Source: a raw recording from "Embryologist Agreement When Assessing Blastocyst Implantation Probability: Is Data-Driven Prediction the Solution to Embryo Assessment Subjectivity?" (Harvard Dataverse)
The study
The deposit holds 143 time-lapse recordings, each of one human IVF embryo. Its spreadsheets show that embryologists and a model graded the videos for implantation probability, and that three embryologists gave Gardner scores. There are no treatment or control groups.

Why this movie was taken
It is one recording of the collection, not chosen for what it shows, and may be uneventful. One living embryo lies in a round microwell of a time-lapse incubator (EmbryoScope-type, inferred); the large ring is the well wall. Grey is label-free transmitted light at one focal plane; there is no fluorescent marker. 352 frames, about 20.1 min apart (slightly uneven), run from 1.1 h to 118.4 h on the instrument's clock: frame 100 = 34.1 h, 200 = 67.5 h, 300 = 101.1 h. Clock zero is not stated (inferred: insemination). No stimulus or treatment is recorded; insemination method, culture conditions, pixel size, and this embryo's grade and outcome are not given. Made from compressed video, shrunk to 360 px, corner labels blanked, fixed contrast, no registration. Abrupt whole-field changes of position, focus or brightness are probably from the instrument or handling.

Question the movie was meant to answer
What visible changes, if any, does this embryo undergo, when do they occur, and what in its appearance could be used to grade it?

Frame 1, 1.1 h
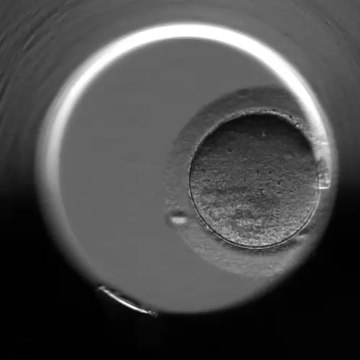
The system is one human egg, about to try to become an embryo: a single large cell inside the zona pellucida, the glycoprotein coat that later holds the dividing cells together. After sperm entry, calcium oscillations normally release the egg from meiotic arrest, a second polar body is extruded, and male and female pronuclei form, approach each other and break down before the first mitosis. Early cleavages then split the egg's cytoplasm without growth, running largely on maternal RNA and protein until the embryonic genome takes over around the four- to eight-cell stage; compaction and a fluid-filled blastocyst follow by about day five. The recording asks whether and when this embryo passes these steps, and whether timing, symmetry, fragmentation and blastocyst form could grade it.

At 1.1 h the egg is still one undivided, round cell with finely granular cytoplasm, a smooth, continuous membrane and almost no perivitelline space beneath a broad zona. No pronuclei are visible, as expected this early if the clock starts at insemination, and I cannot identify a polar body with confidence at this focus. Fertilization is therefore unproven. The zona looks largely free of cumulus cells, which would fit ICSI, but that is a guess.

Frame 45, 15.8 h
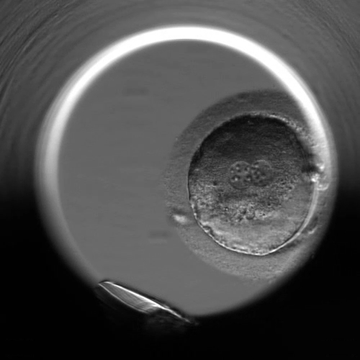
The egg is now a two-pronuclear zygote, so the earlier doubt about fertilization is resolved: this looks like normal fertilization. No pronuclei are visible at 7.1 h, but two small ones emerge at 7.4–7.8 h, a little apart and not far from the cell centre. They come into contact at about 9 h and enlarge, while the pair first drifts outward, to nearly half a radius off-centre by 11.8 h, and only then returns to near the centre by 15.8 h. Import of nuclear proteins probably drives the swelling; in other work, dynein pulling along sperm-aster microtubules brings pronuclei together and centres them, ready for a shared first spindle. The early outward drift is not explained by centring, and could reflect the first capture of one pronucleus by the other or rolling of the cell. The dark dots inside are nucleolar precursor bodies, numerous and still mostly scattered, a feature used in zygote scoring.

The cytoplasm also reorganizes: from about 10.8 h a clearer cortical zone spreads along one side, opposite the pronuclei, as granular material gathers inward, probably mitochondria and other organelles withdrawing along microtubules. The egg becomes less round. Refractile material beside the well wall grew more distinct by 6.1 h and could include a polar body, but the wall obscures it.

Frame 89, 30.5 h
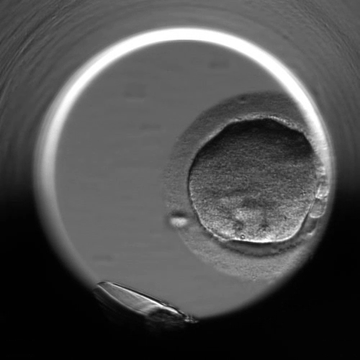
The zygote has completed its pronuclear phase and probably entered its first mitosis: both pronuclei are still sharp at 28.2 h and gone one frame later, at 28.5 h, while the cell remains undivided. Beforehand the pair turned oblique, and the nucleolar precursor bodies, scattered at 15.8 h, gathered at the pronuclear junction by 25.5 h, looking fewer and larger. In other work, dynein and microtubules cluster chromosomes with these bodies at the interface near the centrosomes, helping unite the parental genomes on the spindle. If zero is insemination, breakdown is late: in one time-lapse series it came near 25 h in embryos that became blastocysts [PMC4074839].

The clear cortical zone fades by 28.2 h as granular cytoplasm spreads back. From about 29 h the cortex pulls away from the zona and becomes angular by 30.5 h, opening perivitelline space, probably through actomyosin tension before cleavage. Rounded bodies beside the cell are now clearer, probably polar bodies or fragments.

A smaller round structure, clearest at 23.2–25.5 h, lacks nucleolar bodies and is still there at 29.5 h, after both pronuclei have broken down. A third pronucleus should have dissolved in the same mitosis, so this is most likely a vacuole, and the reading of normal two-pronuclear fertilization stands.

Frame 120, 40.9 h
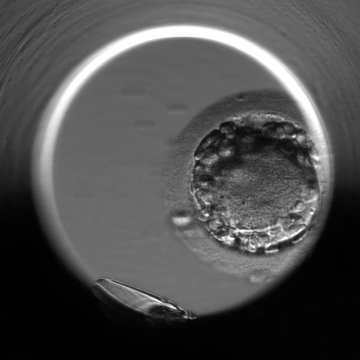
The zygote makes its first cleavage, shedding many fragments as it divides. One furrow opens at 31.2 h; by 31.5–31.8 h notches on opposite sides are joined by a line across the whole cell, with small blebs clustered at both ends. Cleavage follows pronuclear breakdown by about 3.3 h. From 32.5 h one daughter rounds up and slides along the other, so that from 32.8 to 34.9 h two large outlines overlap in depth. By 36 h the focal plane holds one granular mass with a smooth, clear lobe showing behind it, both overlain by small round fragments that nearly encircle the mass by 40.9 h.

That mass is only about 60% of the egg's diameter, roughly a quarter of its volume if spherical, so it cannot be an undivided zygote unless most cytoplasm was lost. A second blastomere lying above or below it is likelier; regression of the furrow after 35 h remains possible but is not seen.

Because blebbing starts at the furrow, misdirected actomyosin contraction seems likelier than primary apoptosis. I see no convincing nucleus, so chromosome segregation is unknown. Heavy fragmentation would grade poorly: fragments remove cytoplasm, and possibly chromosomes, needed for further cleavage.

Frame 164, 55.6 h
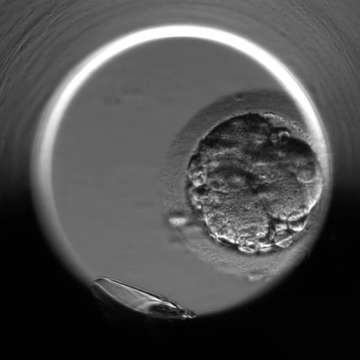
The embryo goes through its second round of cleavage. It is unchanged until 42.5 h; a notch opens at 42.9 h, and by 43.2–43.5 h deep clefts separate three large lobes, with a further outline overlapping one of them, which spread to fill most of the zona. These are probably the three or four blastomeres produced when two cells divide almost together. The interval of about 11 h from the first cleavage matches an ordinary second cell cycle, which averaged 10 h in one time-lapse series [PMC4074839]. Together with the amount of cytoplasm that reappears, this favours two overlapping cells beforehand over one large cell splitting several ways. If the first cytokinesis had regressed, a doubled chromosome set and a multipolar spindle would be the concern, but nothing here requires it.

Fewer fragments are visible at 43.5 h; some may have been reabsorbed, squeezed aside or hidden. By 45.9 h the boundaries blur as the cells press together, then partly return. From 48.2 h the embryo changes little. A smooth round body in the outermost blastomere could be a nucleus, vacuole or overlying fragment. Uneven cells, persistent fragments and no clear further division by 55.6 h fit a four-cell stage running a few hours late, with a poor grade.

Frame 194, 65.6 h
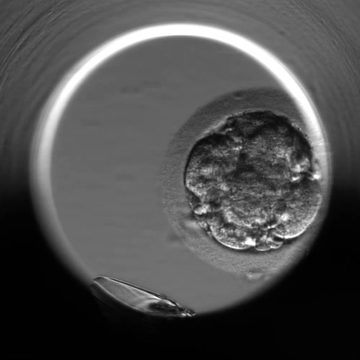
The embryo completes another round of cleavage, so its cell cycles are still running despite the heavy fragmentation. At 57.2 h a notch opens in the outermost blastomere; by 58.9 h deep clefts separate at least five large lobes, probably blastomeres, where three or four were evident before. The new lobes appear within about 1.7 h, so their mitoses were probably close in time, about 14 h after the previous burst, an ordinary third cycle [PMC4074839]. Cells hidden at this focus prevent a firm count and say nothing about whether chromosomes segregated correctly.

The round body in that outer blastomere is no longer recognizable there at 57.2 h, while a similar one sits in the notch and remains near it, which favours a fragment over a nucleus.

From 60.6 h the arrangement holds and cell edges soften slightly, perhaps through early adhesion, but the outline stays lobed, so the embryo has not compacted. In other embryos the major genome activation falls around this stage. Fragments persist in the clefts and cells remain uneven, keeping the grade poor, though continued cleavage argues against arrest.

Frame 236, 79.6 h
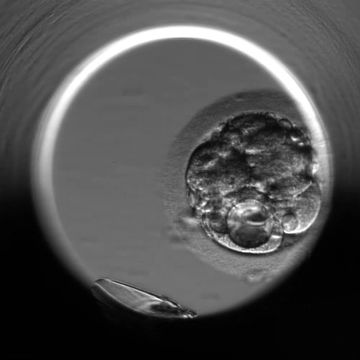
One outer blastomere is filling with fluid: it develops large vacuoles while the rest of the embryo has not yet compacted. At 70.3 h its boundary sharpens and a faint round outline, possibly a nucleus or early vacuole, lies nearby. Smooth, clear bodies are present by 72.6 h, two are distinct by 75.0 h, and one then swells to about two-fifths of the embryo's width by 79.6 h, squeezing granular cytoplasm into a crescent. A smaller one persists beside it within the same cell, so complete fusion did not occur. Ion transport drawing in water, perhaps with endocytic vesicles merging, probably drives the growth.

Early blastocoel formation is an alternative, but this fluid seems enclosed within one cell, without an epithelium to seal a cavity. In one large series, vacuoles first seen on day 3 or 4 went with modestly lower blastocyst formation, 51% against 55%, and with fewer good-quality blastocysts as vacuole size rose [PMC9627164].

Elsewhere, clefts sharpen by 75.0 h, so any early adhesion was not lasting; further divisions are possible but cannot be counted. Large vacuoles and persistent fragments both lower the grade.

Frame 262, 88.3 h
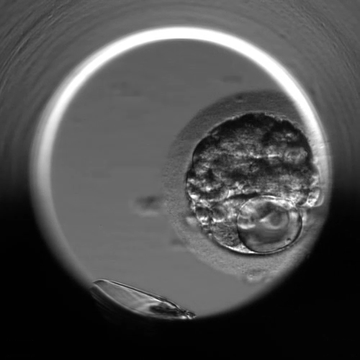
The embryo divides again and then begins to compact. Little changes until 82.6 h. Between 82.6 and 85.3 h, the large lobes give way to many smaller cells separated by sharp clefts. By 88.3 h most cell borders blur, the clefts fill in and the upper outline rounds. The outer blastomere beside the vacuolated cell also divides or remodels and draws inward, leaving a small body at the margin. In other embryos, E-cadherin adhesion and rising cortical actomyosin tension pull cells together like this.

The vacuolated cell has not joined them. Its vacuole widens steadily to nearly half the embryo's width, stretching much of the cytoplasm into a thin rim, so compaction looks partial. It swelled before compaction, which favours a vacuole over a blastocoel.

The second, smaller vacuole in that cell is lost: it fades as granular cytoplasm fills its place by 84.6 h, and may have shrunk, merged with the large one or moved out of focus. A different round body, in the neighbouring blastomere, vanishes at about 83 h as that cell appears to divide, so it was probably a nucleus. Compaction improves the outlook slightly; the vacuole and excluded fragments still count against it.

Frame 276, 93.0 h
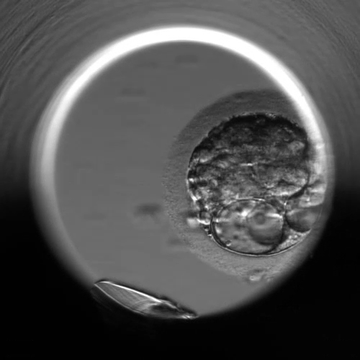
The embryo's main cell mass finishes compacting into a morula, while the vacuolated cell stays outside and appears to try to divide. Between 88.3 and 90.7 h most remaining borders and clefts blur and the mass becomes a smooth dome; by 93.0 h its edge also pulls away from bodies left beside the well wall. Tightening junctions and cortical tension probably do this, sorting adhesive cells inward and excluding fragments or less competent cells.

The vacuolated cell rounds up by 90.0 h, then by 90.7 h pinches abruptly, with a narrow waist between the vacuole and a new smooth body beside it. Its granular cytoplasm, previously on the far side of the vacuole, now lies near that body. This fits cytokinesis with very unequal inheritance of the vacuole, but pinching-off of fluid or rotation of the cell could look similar.

The vacuole persists, so I see no blastocoel. At about 91 h, compaction is broadly on time, but partial, which still lowers the grade.

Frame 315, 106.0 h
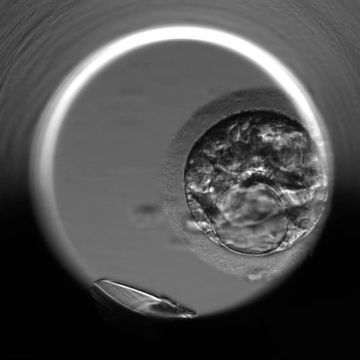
The compacted mass loosens, reorganizes and probably begins to cavitate. At 95.3 h wedge-shaped cells reappear, their borders converging near the centre, and by 97.3 h small round bodies lie where they meet. These could be trapped fragments, inner cells or tiny fluid pockets. A cleft above the vacuolated cell at 99.4 h does not clearly persist. From 101.7 h the mass looks divided into smaller units, suggesting further divisions.

By 104–106 h the outline smooths and spreads against the zona, filling the space beside the vacuole, where thin strands of cytoplasm now stretch toward the zona. In other embryos, outer cells seal with tight junctions and Na⁺/K⁺-ATPase draws water between them; an early trophectoderm doing this is probable here.

The vacuole grows taller and stays sharply round, so I cannot yet separate it from a blastocoel. Its neighbouring body becomes granular and later flattens, favouring a cell over pinched-off fluid. No inner cell mass is identifiable, so Gardner grading remains premature.

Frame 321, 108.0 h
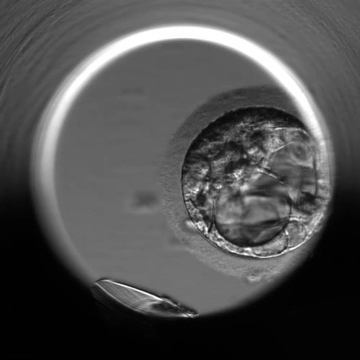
The embryo opens a larger fluid space and is now probably an early blastocyst. The round vacuole first moves off the zona toward the centre between 106.0 and 106.7 h, as granular cytoplasm fills in behind it. By 107.0 h its sharp outline is gone, and a clear, angular space lies beside the cell mass. That space widens until 108.0 h, when its lower end is rounded again.

Loss of the round outline with fluid remaining could mean that the vacuole opened into a forming blastocoel. The rounded contour at 108.0 h argues against this: it is as wide as the vacuole was at 106.0 h. More probably the vacuolated cell rolled out of focus and back while a separate blastocoel opened beside it. Movement on this scale within an hour suggests that the cell is only loosely held by its neighbours.

A thin cellular rim now separates the fluid from the zona, probably early trophectoderm, and the embryo's outline enlarges by about 6% in radius, fitting rising fluid pressure. Because granular cytoplasm passed between the vacuole and the zona, the vacuolated cell may no longer be wholly outside the wall. The granular mass opposite could contain inner cell mass, but none is distinct enough to grade.

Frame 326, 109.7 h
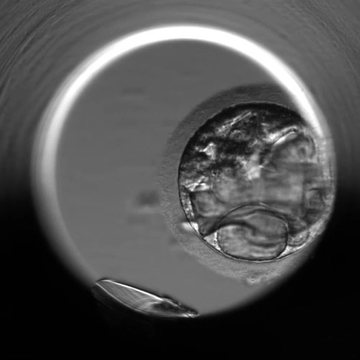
The embryo is now clearly a blastocyst, because a true blastocoel expands beside the old vacuole: by 108.4–108.7 h the vacuole again has a complete round outline, with separate clear fluid between it and the granular mass. From 109.0 h that space widens toward the vacuole and along the cell mass. The vacuole is pressed against the zona and flattens by 109.7 h, losing nearly a third of its height. Blastocoel pressure may now exceed its own, but its width does not increase in compensation, so it may also be losing fluid, unless it bulges in depth.

A curved membrane arches over the vacuole toward the zona, with wedges of granular cytoplasm at its sides. Trophectoderm probably stretches across it, leaving the vacuolated cell outside the epithelium, though it could be part of the wall.

The embryo's outline also enlarges slightly, consistent with continued ion-driven water entry through a working seal. The granular mass is confined to the opposite side; inner cell mass may lie there but cannot yet be graded. Cavitation improves the outlook, while the vacuole remains a defect.

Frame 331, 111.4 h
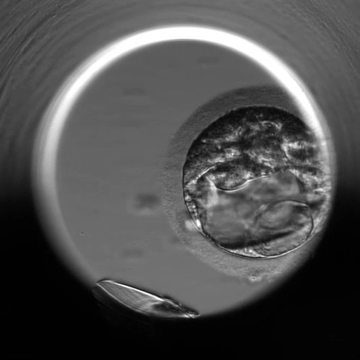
The blastocyst partly collapses, then begins to rearrange around its remaining fluid. Between 110.0 and 110.4 h the blastocoel loses most of its clear space, the granular cells sag into it and the embryo's outline shrinks. The fall is about 5% in radius at once and 8–9% by 111.4 h, roughly a quarter of its volume. Such speed fits fluid escaping through a brief break in the trophectoderm's tight junctions, perhaps under pressure or when a wall cell divides. In pooled series, 37% of human blastocysts collapsed, with fewer euploid embryos and pregnancies among them [PMC10546075], though many of those studies counted only larger collapses.

Clear space returns by 110.7 h and widens through 111.4 h, but the outline does not grow. Cells drawing back can explain this; net refilling, and so a restored seal, is not yet shown.

The vacuole becomes rounder as the cavity empties, which fits release of pressure on it. It does not regain its outline area, which stays some 40% below that at 108.7 h, so it has probably lost fluid too, unless it extends in depth. It then shifts along the wall, and the cavity's lower edge crosses its image, so my membrane "arching" over it is less certain.

A rounded granular bulge enters the cavity at 111.0 h, then broadens. It could be inner cell mass or loosely packed wall cells, so grading remains tentative.

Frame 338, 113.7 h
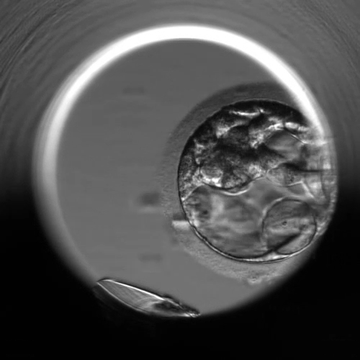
The blastocyst regains the size lost in the collapse: its outline changes little until about 112.7 h, then enlarges steadily to about its pre-collapse radius by 113.7 h, pressing back against the zona. Net growth therefore resumes only some 2.5 h after the fluid loss. It fits a trophectoderm that has resealed and is again pumping ions, with water following.

From 113.1 h a second clear space opens within the granular mass beside the well wall, widens by 113.4 h and persists, with a bridge of cells separating it from the main cavity. Its angular shape suggests fluid between cells, probably a side pocket of the blastocoel, rather than another vacuole.

The bulge I proposed as inner cell mass flattens by 112.1 h, so that candidate was transient. A wall cell also rounds into the cavity at 112.1 h and then flattens, perhaps around division. Rounded lobes sharpen at 113.1–113.4 h; the larger is a better inner cell mass candidate, but looks loose and is not yet firmly gradable. The vacuole survives and is nearly circular by 113.7 h, at about three-quarters of its width at 108.7 h, which supports a loss of fluid.

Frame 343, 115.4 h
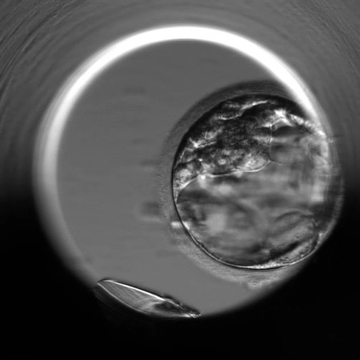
The blastocyst joins its side pocket to the main blastocoel, making one large cavity. The bridge of cells between them withdraws: at 114.1 h it has pulled back to a blunt lobe on the granular mass, and by 114.4 h clear fluid runs past its tip. The cells probably lost their grip on the far wall as fluid pressure rose and were drawn back by cortical tension and adhesion to their neighbours. This supports my reading of the pocket as fluid between cells.

The lobe then flattens into the mass, whose border becomes smoother and more continuous by 115.4 h. This tighter mass is the best inner cell mass candidate so far, though trophectoderm overlying it could look similar.

The embryo's outline enlarges steadily past its pre-collapse size, so the epithelium is sealed and pumping, and the stretched zona is visibly thinner, down by about a quarter since 113.7 h where its outer edge is clear. The vacuole's outline grows fainter from 114.4 h, but its upper arc and outer side can still be followed at 115.4 h. Drift out of focus explains this better than rupture.

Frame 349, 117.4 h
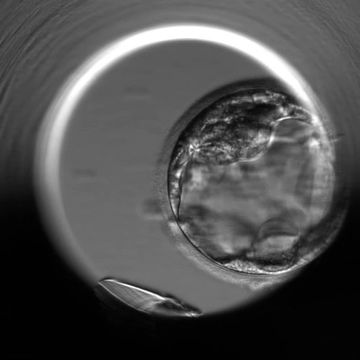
The blastocyst keeps expanding, and its cells separate more clearly into a compact mass and a stretched wall. The outline enlarges and the clear cavity widens, so the trophectoderm is still sealed and pumping. Beside the mass, a wedge of granular cells flattens into a thin rim from 116.1 h, leaving a sharp pinch where several borders converge. Cavity pressure probably stretches these wall cells while adhesion and cortical tension round the mass. Its margin is smoother and more convex from 116.7 h, strengthening it as the inner cell mass candidate. A small round body at that margin from 115.7 to 116.7 h, then lost, could be a vacuole, dying cell or fragment.

The vacuole's contour is clear again at 115.7 h, at about two-thirds of its width at 108.7 h, then flattens and returns as a smaller dome by 117.4 h, with granular cytoplasm beside it. It has not ruptured completely, but it has probably shrunk by losing fluid.

The zona is now about 40% thinner than at 111.4 h. With the enlarged outline, this supports an expanded blastocyst, about Gardner stage 4, with a sparse-looking trophectoderm.

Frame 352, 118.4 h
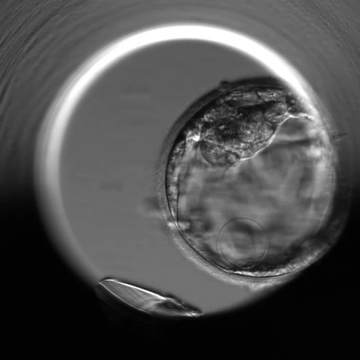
The blastocyst ends the recording expanded and still holding its seal: the large cavity persists and the outline grows by about 2% in radius over the last hour, so the trophectoderm probably keeps pumping. The old vacuole's dome and its adjacent granular cytoplasm disappear from view by 117.7 h. By 118.1 h a complete, thin-walled circle lies farther along the wall, unchanged at 118.4 h. It is as wide as the vacuole was at 115.7 h, so the vacuolated cell may have rolled along the wall. But a blurred round body already lay on that side of the dome before the dome vanished, so a second vesicle coming into focus is at least as likely.

The compact mass develops a rounded lower lobe, and a small round body appears at its margin from 118.1 h, perhaps a vacuole, a dying cell or a fragment. Cell outlines within the mass are clearer by 118.4 h, so it remains the likely inner cell mass, moderately cohesive.

I would grade this tentatively as Gardner stage 4 with sparse trophectoderm: the embryo is about a third wider than the egg was, and the zona is about half as thick as at 111.4 h. No hatching is evident. Severe early fragmentation and late vacuolation remain adverse signs, although the embryo recovered enough to blastulate; chromosomes and implantation cannot be judged here.

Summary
A human embryo first partitions egg cytoplasm by cleavage, then uses adhesion, tight junctions and ion-driven water transport to build a blastocyst. Here, pronuclei appear at 7.4–7.8 h, drift outward, return to near the centre by 15.8 h and disappear at about 28.4 h. The first cleavage at 31–32 h sheds many fragments; it probably completes, with the two cells then overlapping in depth. Further cleavage bursts follow at 43–44, 57–59 and 83–85 h, with ordinary spacing between the first three rounds. One blastomere develops a large vacuole from about 72 h. The other cells compact by 93 h, leaving it outside, then loosen and probably begin cavitating around 104–106 h. A distinct blastocoel is clear by 109 h. It partly collapses within about 20 minutes near 110 h, and the embryo regains its size by 113.7 h, so the epithelium reseals. A side pocket joins the main cavity at 114.4 h. By 118.4 h, a stretched wall and compact mass, probably trophectoderm and inner cell mass, surround a large cavity. No hatching is seen.

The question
The movie answers the question clearly for the main stages and partly for grading. The egg at 1.1 h, uneven fragmented blastomeres at 55.6 h, partial morula at 93.0 h, partly collapsed blastocyst at 111.4 h and expanded blastocyst at 118.4 h show the sequence. Late pronuclear breakdown (if zero is insemination), fragmentation, vacuolation and collapse lower the grade; regular cleavage intervals, blastulation and expansion raise it. The zona at 118.4 h is about half as thick as at 111.4 h, and the embryo is about a third wider than the egg, which supports Gardner stage 4. The inner cell mass looks moderately cohesive and the trophectoderm sparse, but one focal plane leaves both letters tentative. Chromosomes and implantation remain unknown.

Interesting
First, the embryo blastulates after heavy fragmentation at its first cleavage, and leaves the vacuolated cell out of compaction. In other embryos, when vacuolated cells were left out, mosaicism was lower than when they joined, and euploidy and implantation were like those of vacuole-free embryos [PMC9627164]. Recovery is certain; that exclusion helped here is a guess. Imaging chromosomes and spindles in research-consented embryos, plus single-cell sequencing of blastocyst and excluded cells, would test this.

Second, the vacuole swells before compaction, flattens as the blastocoel fills and rounds when it collapses, so it may respond to cavity pressure. It never regains its size: its width at 115.7 h is about two-thirds of that at 108.7 h, suggesting lasting fluid loss. I am moderately confident, because one focal plane cannot exclude a change of depth, and the late circle may be another vesicle. Three-dimensional membrane imaging with controlled cavity deflation would test it.

Third, fluid collects in separate pockets that merge. After the collapse, clear space reappears within 20 minutes, but the outline regrows only from about 2.5 h later. Cells may therefore draw back first, with net pumping through a repaired seal following. The pockets' merger is fairly secure; the leak site is unknown. Live tight-junction imaging, a fluorescent dextran leak assay and Na⁺/K⁺-ATPase inhibition with ouabain would test this.

